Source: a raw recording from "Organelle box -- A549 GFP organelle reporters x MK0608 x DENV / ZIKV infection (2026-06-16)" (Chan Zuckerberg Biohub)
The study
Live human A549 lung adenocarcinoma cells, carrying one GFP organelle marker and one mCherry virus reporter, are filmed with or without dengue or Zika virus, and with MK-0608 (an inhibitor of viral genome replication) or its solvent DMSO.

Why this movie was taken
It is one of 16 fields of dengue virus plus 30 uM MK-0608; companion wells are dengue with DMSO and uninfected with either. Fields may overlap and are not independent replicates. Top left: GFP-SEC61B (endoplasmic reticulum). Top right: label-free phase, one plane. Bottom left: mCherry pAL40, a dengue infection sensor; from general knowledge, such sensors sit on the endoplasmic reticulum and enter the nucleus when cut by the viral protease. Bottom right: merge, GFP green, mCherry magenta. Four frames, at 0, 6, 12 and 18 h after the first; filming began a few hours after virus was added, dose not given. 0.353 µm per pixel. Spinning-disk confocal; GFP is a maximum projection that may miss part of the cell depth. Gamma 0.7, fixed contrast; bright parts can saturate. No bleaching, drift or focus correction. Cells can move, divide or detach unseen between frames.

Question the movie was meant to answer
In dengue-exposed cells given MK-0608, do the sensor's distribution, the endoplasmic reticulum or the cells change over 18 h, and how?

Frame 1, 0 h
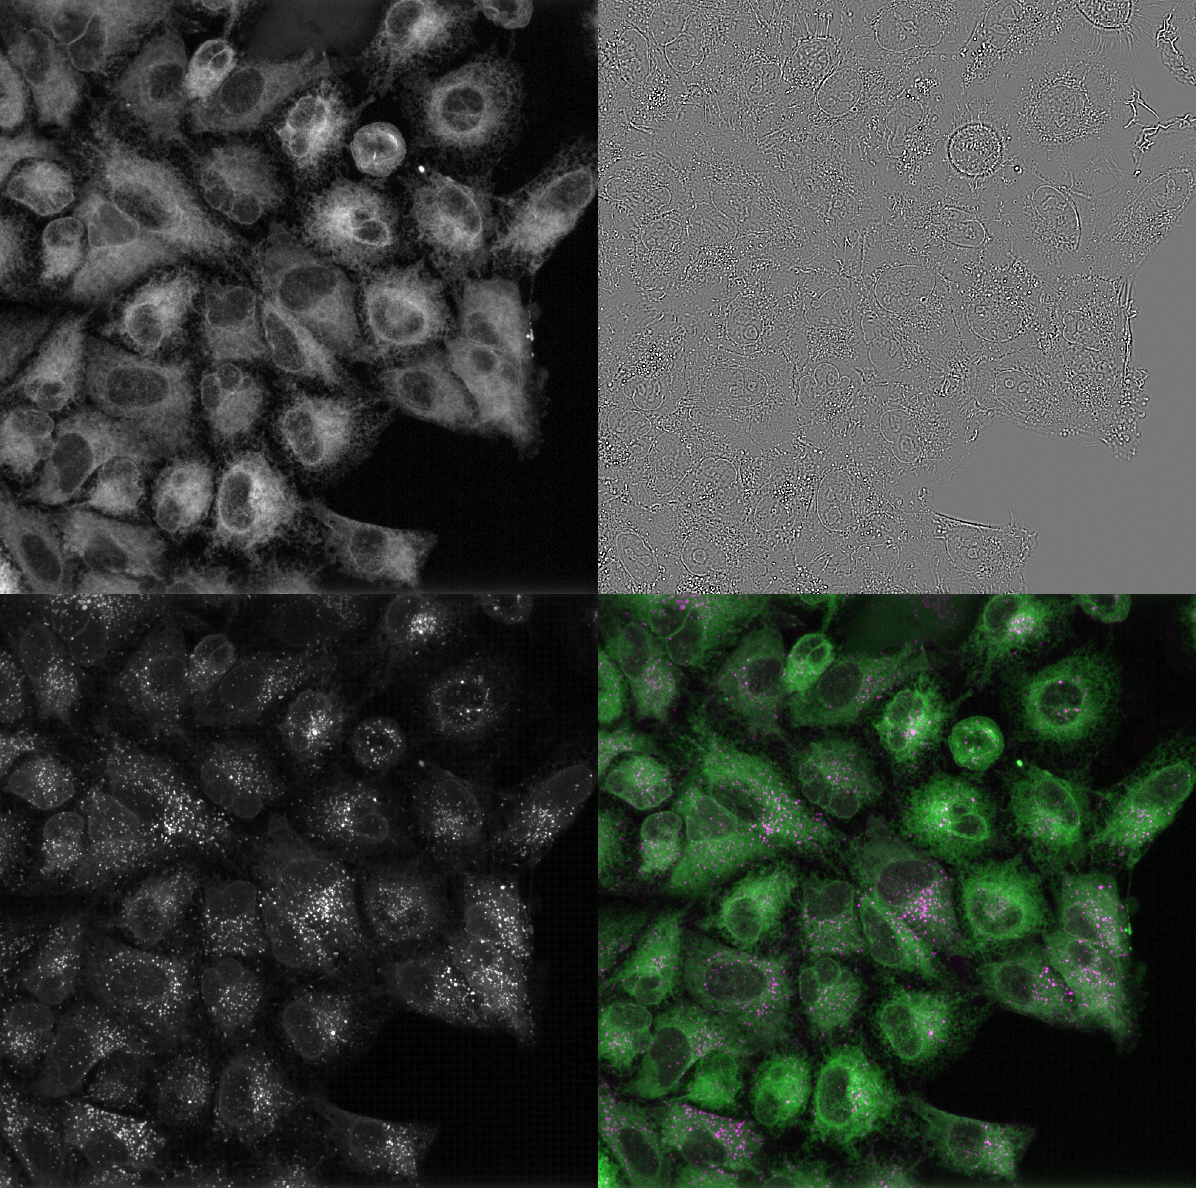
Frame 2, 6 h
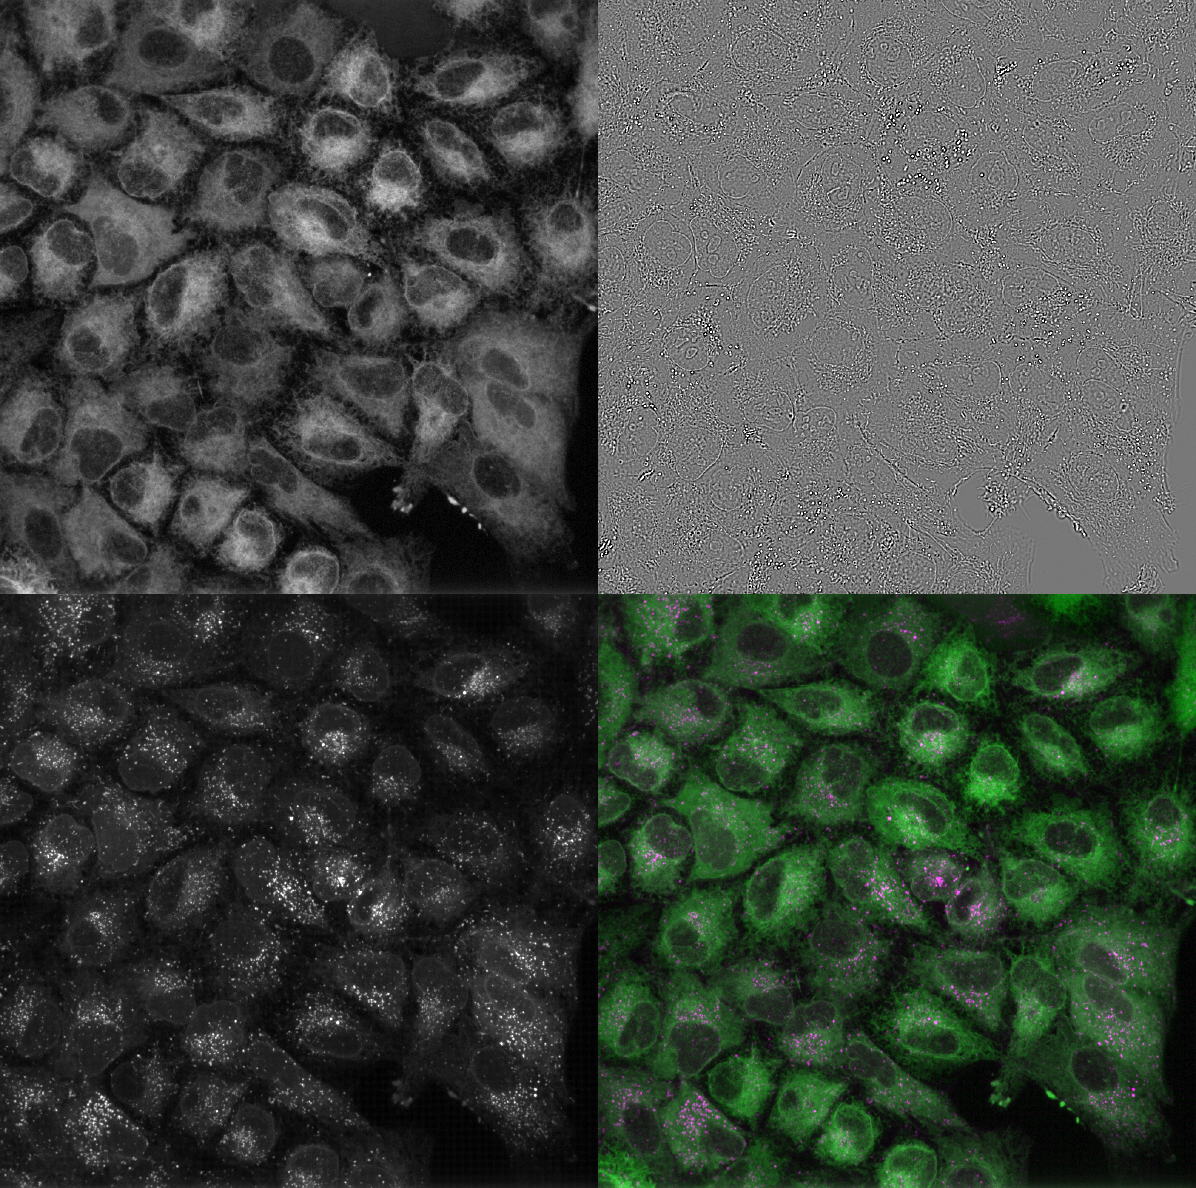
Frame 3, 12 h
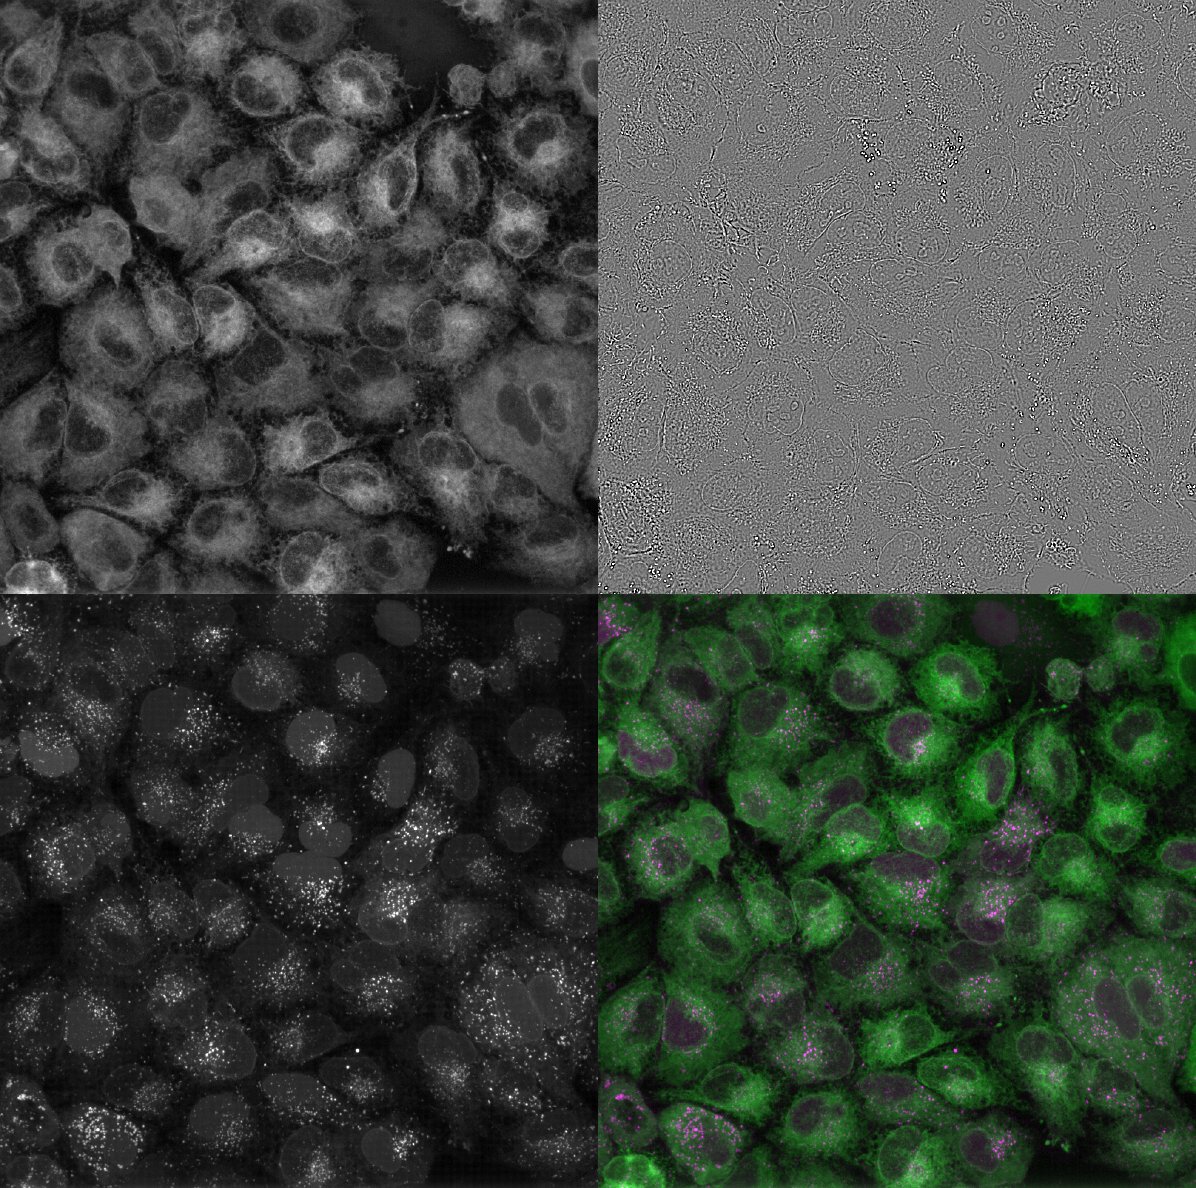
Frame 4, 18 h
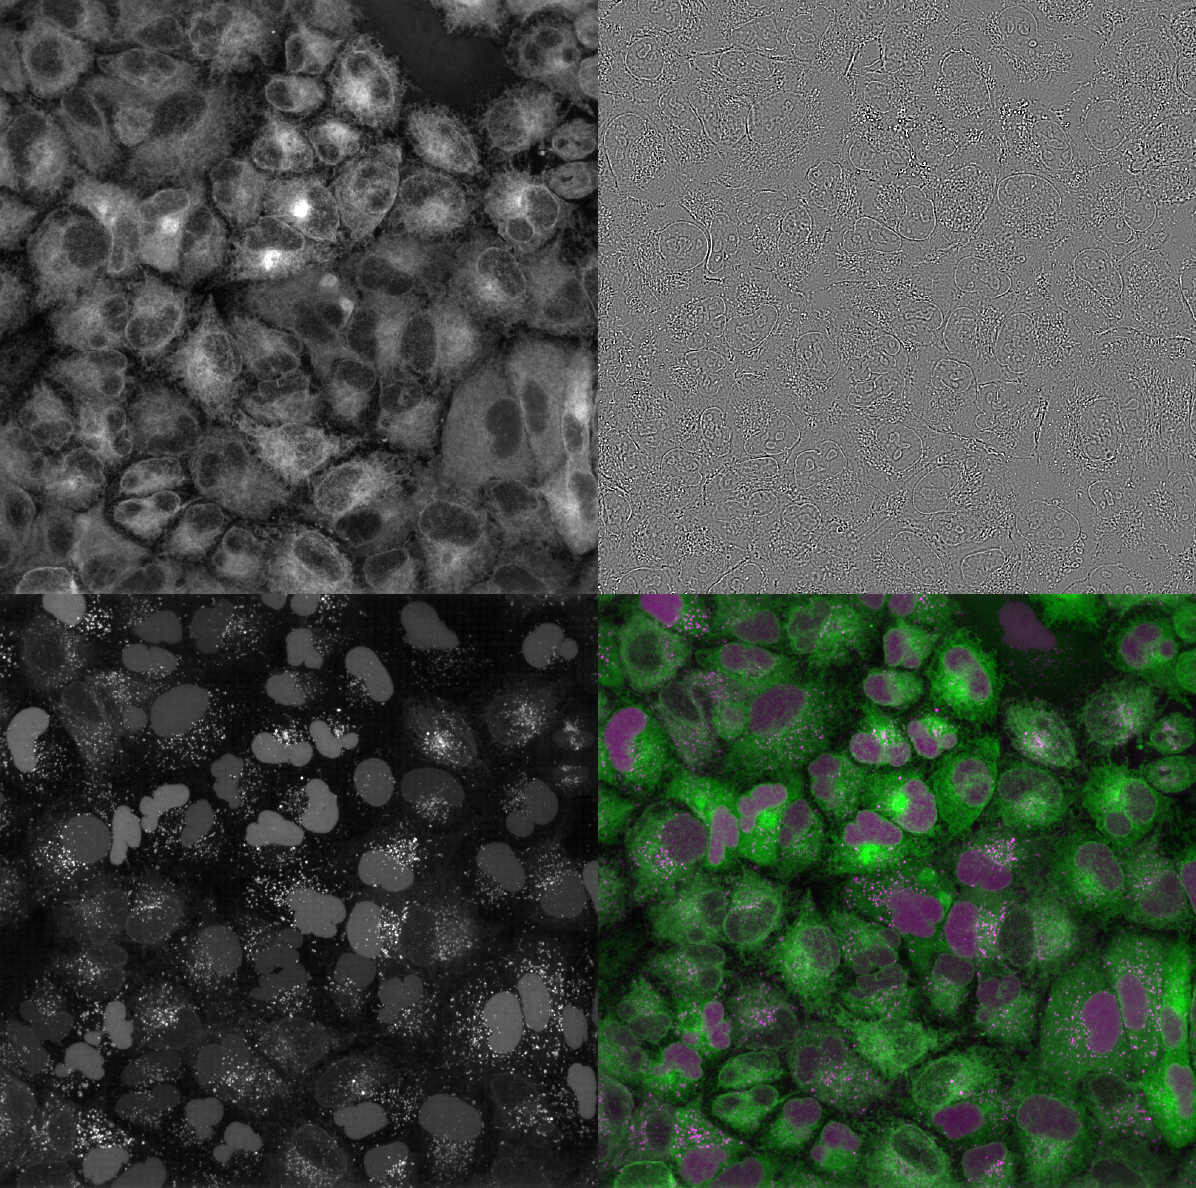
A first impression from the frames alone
Under MK-0608 most cells cut the sensor but very few reorganise their ER. By 18 h about 49 nuclei clearly hold mCherry, but only about three cells have gathered SEC61B into a compact juxtanuclear mass. The notes count roughly 30 and 40 such masses in two dengue fields without drug. A second field of this drug-treated well had many filled nuclei but only two masses. Flavivirus protease is made by translating the genome, whereas ER remodelling depends on abundant non-structural proteins and probably on replication. Inference: the drug may leave cells with enough protease to cut the sensor but below the threshold for remodelling. A plain delay is the main rival, because masses could follow cleavage by several hours. Fields without drug compared when they have the same number of filled nuclei would separate the two.

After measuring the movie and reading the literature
Drug-treated cells show infection, but less membrane clumping
With a drug that blocks dengue genome copying, many cells still cut the infection sensor by 18 hours, but in the fields examined fewer of them gathered their endoplasmic reticulum into a dense clump than undrugged cells at a similar stage of sensor cutting; a slower response is not excluded.

Not testable here: later frames, doses, replicate wells and viral protein or RNA staining. So the cause is untested, and the claim covers three fields of one drug well against two fields of one undrugged well.

In undrugged dengue-infected cells the sensor enters nuclei mainly between 6 and 12 h, and the ER often gathers into a dense mass beside the nucleus. With MK-0608 the sensor still enters many nuclei, mostly between 12 and 18 h, but the ER usually stays a spread network. At 18 h strong masses were found in 8 of 94 filled, GFP-positive drug cells and 45 of 82 undrugged ones. The uninfected drug field had no filled nuclei. The observation is real.

A same-hour comparison cannot separate a weak response from a late one, so drug cells at 18 h were compared with undrugged cells at 12 h, matched for nuclear mCherry and nuclear/cytoplasmic ratio. Scores exceeded 3 in 7 of 38 against 21 of 38; regression gave a factor of 0.67, kept whichever field is left out. Crops scored without labels gave masses in 4/33 against 13/34, weakening to 11/33 against 20/34 (p=0.05) under a looser rule.

Several results pull the other way. Raw peak brightness did not differ in the pairs (p=0.13). Score is unrelated to nuclear mCherry, so only the ratio match carries weight. In the main field, 3 of the 4 cells with ratio 9-12 scored above 3, like undrugged cells, and D1 exceeded C6 at ratio 5-7. Of five D1 cells filled at 12 h and followed for 6 h, none exceeded 3, but of three such undrugged cells (6 to 12 h) only one did. The tracking therefore does not separate delay from threshold. That 31-39% of undrugged cells had strong masses at 12 h, mostly within 6 h of filling, is better evidence against a pure delay.

Could the data form have made it? GFP is a maximum projection, so a rounder cell or overlapping neighbours can look clumped; how mCherry was projected is not stated. Gamma was undone; saturation is commoner in undrugged fields and would understate the difference. Drug fields look more crowded, and density was not corrected. A two-fold or larger gap at fixed contrast is unlikely to come from display alone (inference).

The best reading is less viral product per drugged cell: enough to cut a cumulative sensor, often too little, or too recent, to gather ER. In print, sensor and ER signal rise together in infected cells (PMC9640912), and non-structural proteins alone can remodel ER (PMC6714791). I found no cell-by-cell comparison under a polymerase inhibitor. The direction is expected. Filming to 36-48 h with NS3 and dsRNA staining would decide.

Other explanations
1. Pure clock delay (whole programme shifted): predicts D 18 h to equal C 12 h at matched sensor state. Matching is against it, but frames are 6 h apart, the delay may exceed 6 h, and undrugged tracking was 3 cells only; about 0.2 as sole cause.
2. Slower accumulation after first cleavage, masses common by 24-36 h: not excluded; the score rises with cleavage ratio in D (rho 0.32) as it predicts; about 0.35, counted within the 0.6.
3. RNA synthesis itself drives ER gathering: untested; about 0.08.
4. Drug acts on host ER or on its ability to cluster: B8 has an ordinary network, but that does not test clustering in infected cells; under 0.05.
5. Well, density or display artefact: drug fields look more crowded and the score depends on crowding and empty space; local density was not put into the regression. Top-hat and label-hidden scoring agree. One well per arm; about 0.1.
6. Sensor entry without infection: 0 cells above ratio 3 in B8; unlikely.

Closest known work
Nearest: PMC9640912 (selected passages opened): live dual reporter of dengue protease cleavage and ER in U2OS cells; nuclear reporter and perinuclear ER signal rise together and correlate per cell (14 infected cells). Same paired readout. Left as new: the same pair under a polymerase inhibitor, with lower ER gathering at a similar cleavage ratio.
PMC10754076 (passages opened): Zika and dengue concentrate ER into perinuclear compartments in step with viral RNA; bortezomib and a fatty-acid synthase inhibitor reduce them. Same ER phenotype reduced by drugs; not a polymerase inhibitor, no per-cell protease match in the passages read.
PMC6714791 (passages opened): tick-borne encephalitis NS1-NS4B expressed without RNA replication dilates ER and makes vesicles; suggests RNA synthesis is not strictly needed, but another virus and EM-scale structures.
PMC4862633 (passages opened): the 7-deaza-2'-C-methyladenosine nucleoside against Zika in Vero cells; antigen almost abolished at 11 uM; no ER or protease sensor in the passages read.
PMC8041242 (reference-list passage only): review.

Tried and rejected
A first segmentation took whole cells as nuclei (rejected). A second accepted perinuclear puncta as nuclei; fixed by requiring a nuclear/perinuclear ratio above 2 or 3. A loose top-hat rule marked 27-67% of many early or uninfected sets and was dropped as unspecific. Tracking over 6 h recovered 5/12 (D1), 1/2 (D10), 15/38 (C12) and 13/37 (C6) cells and pairs nearest nuclei, so can mismatch. A check ended in an error after its main tables; rerun as a check. Thresholds 3, 250 and 300 were chosen after seeing the data. Not run: local density as covariate, and uninfected+DMSO and D11 (five-movie limit).

